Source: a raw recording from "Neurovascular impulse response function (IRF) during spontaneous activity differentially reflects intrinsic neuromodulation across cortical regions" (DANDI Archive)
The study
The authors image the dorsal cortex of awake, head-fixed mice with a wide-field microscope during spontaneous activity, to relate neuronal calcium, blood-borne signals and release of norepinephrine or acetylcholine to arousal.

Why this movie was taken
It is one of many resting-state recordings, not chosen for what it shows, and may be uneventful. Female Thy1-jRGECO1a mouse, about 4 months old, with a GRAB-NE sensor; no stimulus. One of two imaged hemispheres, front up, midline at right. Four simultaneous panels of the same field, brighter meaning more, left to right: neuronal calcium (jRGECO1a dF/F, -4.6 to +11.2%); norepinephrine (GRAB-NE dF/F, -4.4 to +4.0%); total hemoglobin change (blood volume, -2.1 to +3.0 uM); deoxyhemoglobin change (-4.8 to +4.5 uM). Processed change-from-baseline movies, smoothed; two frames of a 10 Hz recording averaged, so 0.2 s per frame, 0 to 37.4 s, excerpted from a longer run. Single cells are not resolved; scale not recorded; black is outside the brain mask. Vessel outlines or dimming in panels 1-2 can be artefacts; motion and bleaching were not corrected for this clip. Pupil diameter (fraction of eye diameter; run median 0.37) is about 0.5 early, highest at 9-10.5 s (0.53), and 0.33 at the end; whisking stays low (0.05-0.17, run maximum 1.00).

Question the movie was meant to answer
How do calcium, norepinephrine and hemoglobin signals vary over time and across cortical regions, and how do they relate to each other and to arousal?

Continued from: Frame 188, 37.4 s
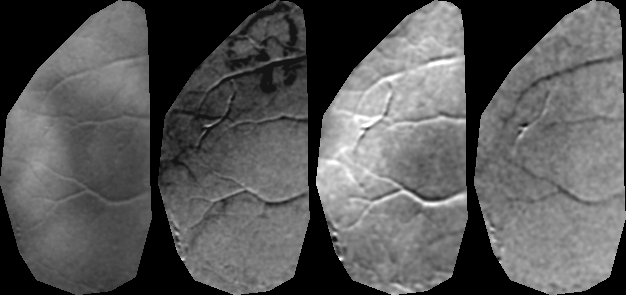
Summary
Excitatory neurons in the dorsal cortex activate in regional bursts, punctuated by one burst that engages the whole imaged cortex, and vessels respond locally about a second later on top of oxygen swings shared by the sheet. Calcium moved between lateral (0 s, 4.6-5.0 s), medial (1.0, 2.2-2.8 s) and posterior territories (7.6 and 27.6 s). At 8.6-10 s, as the pupil was widest, nearly all of the sheet fired, averaging 7.6% at 9.0 s against about 3% in other bursts. Local filling followed posterior bursts at 8.4 and 28.4-29.2 s, the sheet-wide burst medially at 9.6 s, and lateral bursts at 18.6-20.0 and 36.0-37.4 s, and often outlasted the calcium. Deoxyhemoglobin was about 93% shared across the field: it was lowest during early arousal and the big burst, and highest at 12.6 s, two to three seconds after that burst ended, when volume was also lowest. Smaller lows in supply came near 5.2, 17.4, 23.4, 25.8, 31.2 and 33.6 s. GRAB-NE was high from 2 to 12.6 s, apart from brief dips, and lowest at the end. Its fast changes mirrored blood volume with no delay; its slow decline followed the pupil.

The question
The movie answers partly. Calcium combined regional bursts with a shared part, blood volume did the same, and deoxyhemoglobin was mostly shared. Neurovascular coupling is clearest posteriorly (7.4-8.6 and 27.4-29.0 s; calcium leads volume by about 0.8 s, correlation 0.8) and laterally (35.2-37.4 s). Shared calcium and deoxyhemoglobin varied oppositely (correlation about -0.6), so the oxygen swings are not independent of neurons. The norepinephrine relation splits by timescale. Second by second, GRAB-NE rises as volume falls, with no lead that would fit constriction, and it dims along filling arteries, so much of this is probably hemoglobin absorption; wide-field GRAB-NE responses in other mice resembled those of inert GFP (PMC12119086). Yet after removing the part predicted by both hemoglobin signals, the remainder still followed pupil diameter (correlation 0.83 here, 0.85 in another run of this mouse, 0.75 in another mouse). That fits real norepinephrine, since noradrenergic axons track the pupil (PMC10238096), though a few slow swings are weak evidence. Arousal also accompanied higher calcium, and lower frontal but not posterior blood volume.

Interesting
First, frontal vessels lost blood during high arousal (3.6-5.2 and 8.6-12.4 s), even while frontal neurons fired, as medial and posterior vessels filled. The same inverse frontal relation with pupil appeared in two other recordings. Adrenergic constriction or diversion of blood could cause it. Confidence is moderate for the pattern and low for the cause; two-photon arteriole diameters with adrenergic blockade would test it. Similarly, from 22 s the medial territory held less blood than its surroundings.

Second, deep, patchy neuronal silence became common only after 22 s, as the pupil narrowed: up to 24% of the sheet fell below -3% dF/F, against 7% earlier. Silences both preceded and followed bursts, so alternation between quiet and active states in low arousal fits better than each burst suppressing itself. Slow baseline drift is a rival. Confidence is moderate; recording interneurons and thalamic input across arousal levels would separate these.

Third, large deoxyhemoglobin swings came with small volume changes. Flow, post-burst constriction and breathing could all contribute, since respiration alone alters cortical oxygen in awake mice (PMC6893036). I am sure of the swings and unsure of their origin. Recording respiration and blood pressure, and a binding-dead GRAB control for absorption, would help.

